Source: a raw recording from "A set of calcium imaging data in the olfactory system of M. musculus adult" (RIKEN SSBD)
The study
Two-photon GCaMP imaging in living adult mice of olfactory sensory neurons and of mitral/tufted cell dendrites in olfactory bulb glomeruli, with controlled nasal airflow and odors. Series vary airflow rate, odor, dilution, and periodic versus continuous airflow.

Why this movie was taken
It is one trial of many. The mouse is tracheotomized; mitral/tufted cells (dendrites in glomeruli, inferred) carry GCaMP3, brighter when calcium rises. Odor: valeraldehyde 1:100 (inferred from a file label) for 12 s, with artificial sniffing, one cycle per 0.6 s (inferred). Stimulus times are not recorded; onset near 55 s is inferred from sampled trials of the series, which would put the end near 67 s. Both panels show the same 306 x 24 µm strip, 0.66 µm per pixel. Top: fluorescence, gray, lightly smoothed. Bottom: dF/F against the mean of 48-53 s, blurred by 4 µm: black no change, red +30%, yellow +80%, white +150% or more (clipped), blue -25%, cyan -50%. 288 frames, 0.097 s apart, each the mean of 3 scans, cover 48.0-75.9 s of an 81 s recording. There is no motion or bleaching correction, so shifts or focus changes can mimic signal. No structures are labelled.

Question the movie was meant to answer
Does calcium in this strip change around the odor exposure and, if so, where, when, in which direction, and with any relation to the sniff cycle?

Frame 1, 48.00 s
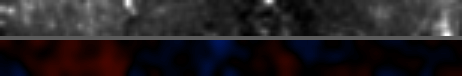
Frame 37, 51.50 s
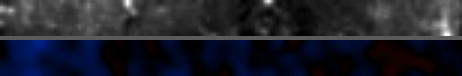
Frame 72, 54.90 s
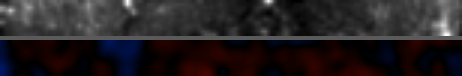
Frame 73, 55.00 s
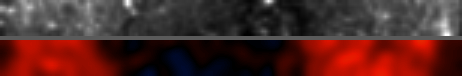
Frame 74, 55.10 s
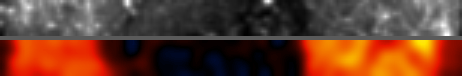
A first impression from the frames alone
The third group may already run opposite to the first tuft before any odor. Seen: several pre-odor frames show opposite signs in these two territories. At 49.56 and 54.32 s the first tuft is low while the middle neuropil is slightly high. At 48.00, 51.11 and 53.54 s the tuft is high and the middle is flat or slightly low. At 51.50 and 51.99 s both are low, so the relation is not perfect. Note 1 also measured an opposite-sign ripple of 1-2% just beyond the bright process. Inference: if the late phase exists at rest, odor amplifies an existing phase assignment, through local inhibition, a delayed air-driven input or out-of-phase airflow sensitivity. It would not be created by a slow valeraldehyde receptor. The notes discuss the antiphase only as an odor response.

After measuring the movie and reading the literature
Late group is already late before odor
In this single recording, one patch of mouse olfactory bulb pulsed weakly about a quarter of a second after its neighbour in 9 of 11 artificial sniffs before odor, and under odor the late pulse grew four- to sevenfold at similar timing.

The question is whether the patch between the bright process and the cell-body region is late only because of valeraldehyde, or already late when the nose receives air alone.

Three needed tests could not be run: odor-free stretches of other trials, a silent-neuropil control, and axial motion. One repeat was possible, the stretch after odor, and it went against a permanent opposition: only 4 of 12 cycles were opposite.

Before odor the patch is already late in this trial. The first tuft oscillates at 12.8% dF/F at the sniff rate (1.664 Hz), and the third group carries a 2.9% ripple lagging it by 143 degrees, about 0.24 s. Third lies opposite the tuft in 9 of 11 cycles. Shuffling cycles does not reproduce it (p=0.0015 for the opposite direction). It is a long lag, not exact opposition. Its margin over slow drift is modest: the largest off-frequency amplitude is 1.8%.

The resting phase reverses near the same two borders as the odor response, around columns 140 and 300. Yet it is not one uniform block: phase slides from -169 to -9 degrees between columns 156 and 300, and the cell-body region, meant as a control, has its own intermediate phase and also responds late to odor.

Artefacts fit less well. Removing six motion traces and three bright-spot traces leaves 2.2% at the same phase, though one bright spot shares the late rhythm. Scatter from the tuft has the wrong sign. Detector leakage predicts a dip when the right group jumps 114% at 55.10 s; third stays at +1% and rises 0.2-0.3 s later. Averaging three scans cannot reverse phase in one region.

During odor the third group grows 4-7 fold and its average phase moves only 20 degrees. This fits odor enlarging an existing late response here. A fixed assignment for all regions fails: right advances 54 degrees; the tuft advances 80, nearly stops, then returns about 115 degrees from rest.

That the ripple exists is seen. That airflow drives it, and whether through late mechanosensory input, inhibition or mitral versus tufted mix, is untested; residual odor is not excluded since stimulus times are missing.

Sniff-locked resting phases that differ among bulb output neurons are known; the nearest paper I opened is PMC7378796. The likely source, Iwata et al. 2017, bears mechanosensory-based phase coding in its title but was not readable. What remains as new is one trial's before-and-during comparison, most likely an example of that known effect.

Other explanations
1) Motion or depth pulsation (about 8%). For: a bright spot at columns 262-276 ripples 3.4% at 165 deg, the same late phase; regressing out three bright spots plus six motion traces lowers third from 2.9% to 2.2%. Against: phase stays 160 deg, still above the off-frequency maximum of 1.7%; lateral ripple is at most 0.09 px, and two bright processes ripple only 0.5-0.8%. Axial motion unmeasured.
2) Scatter, detector undershoot or normalization (about 3%). Tuft scatter would be in phase. A fixed linear leak from tuft1 and right fits 70% of the weighted ripple power, but with -0.47 on right, predicting a dip at onset; third is +1% while right is +114%, then rises.
3) Drift or noise (about 4%). For: ripple varies, 2 of 11 cycles disagree, slow humps. Against: cycle-shuffle, order 1-10 detrending.
4) Breathing or blood flow (about 5%). Against: frequency equals the odor-driven rhythm within 0.001 Hz.
5) Blending of early and late light. The phase gradient across columns 156-300 suggests overlap of sources; it does not create a late phase but blurs the third-group value.
6) Residual odor in the line before onset: not excluded.
7) Inhibition from early glomeruli: not excluded. Third oscillates at 13% when tuft1 is at 1.8%, so tuft1's rhythm is not needed then; right could supply it.

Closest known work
Nearest opened: PMC7378796 (passages). Same - mitral/tufted neurons lock to sniffing without odor, with diverging phases; mitral calcium peaks broadly distributed. Differs - GCaMP6f, natural breathing, cells rather than glomerular strips. Left as new: only the within-trial comparison of one territory's phase before and during odor.
Iwata et al. 2017 (no PMC copy found, not opened): probably the same phenomenon in the same preparation, so even that may not be new.
PMC6597857 (opened, passages): clean-air inhalation excites or suppresses some tufted cells; 0.25 Hz, rare.
PMC8059884 (opened, passages): inhalation-linked glutamate input timing differs by glomerulus; odor-driven.
PMC3610170 (opened, passages): population follows breathing without odor; no glomerulus-specific phases in passages read.
PMC5179112 (abstract only): respiration-synchronized excitation and inhibition without odor.

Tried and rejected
Frame-by-frame sign comparison: only 61% opposite raw, 71% detrended. First registration failed on a library argument, replaced by a linearized one whose gain terms are confounded and unused. Gamma choice: relative phase -142 to -145 deg for 1.0-0.6. Leakage model rejected on onset. Phase-randomized tests gave optimistic post-odor p values; a per-cycle test of relative phase post-odor is not significant (resultant 0.26, p 0.45). Injected 2.3 Hz ripple of 2-2.9% is recovered with 3-24 deg error.

Processing: each frame is the mean of 3 scans (0.097 s), ROIs are spatial means, and the excerpt starts at 48 s. Sampling at about 6 frames per cycle resolves 1.66 Hz without aliasing it; averaging shrinks amplitude equally in all regions and cannot reverse phase in one. Smoothing mixes neighbours and could blur the phase gradient. An alias of something faster than 5 Hz landing within 0.001 Hz of the sniff rate is unlikely. dF/F is from my gamma inversion with offset unsubtracted, so percentages are approximate; phases are not affected.

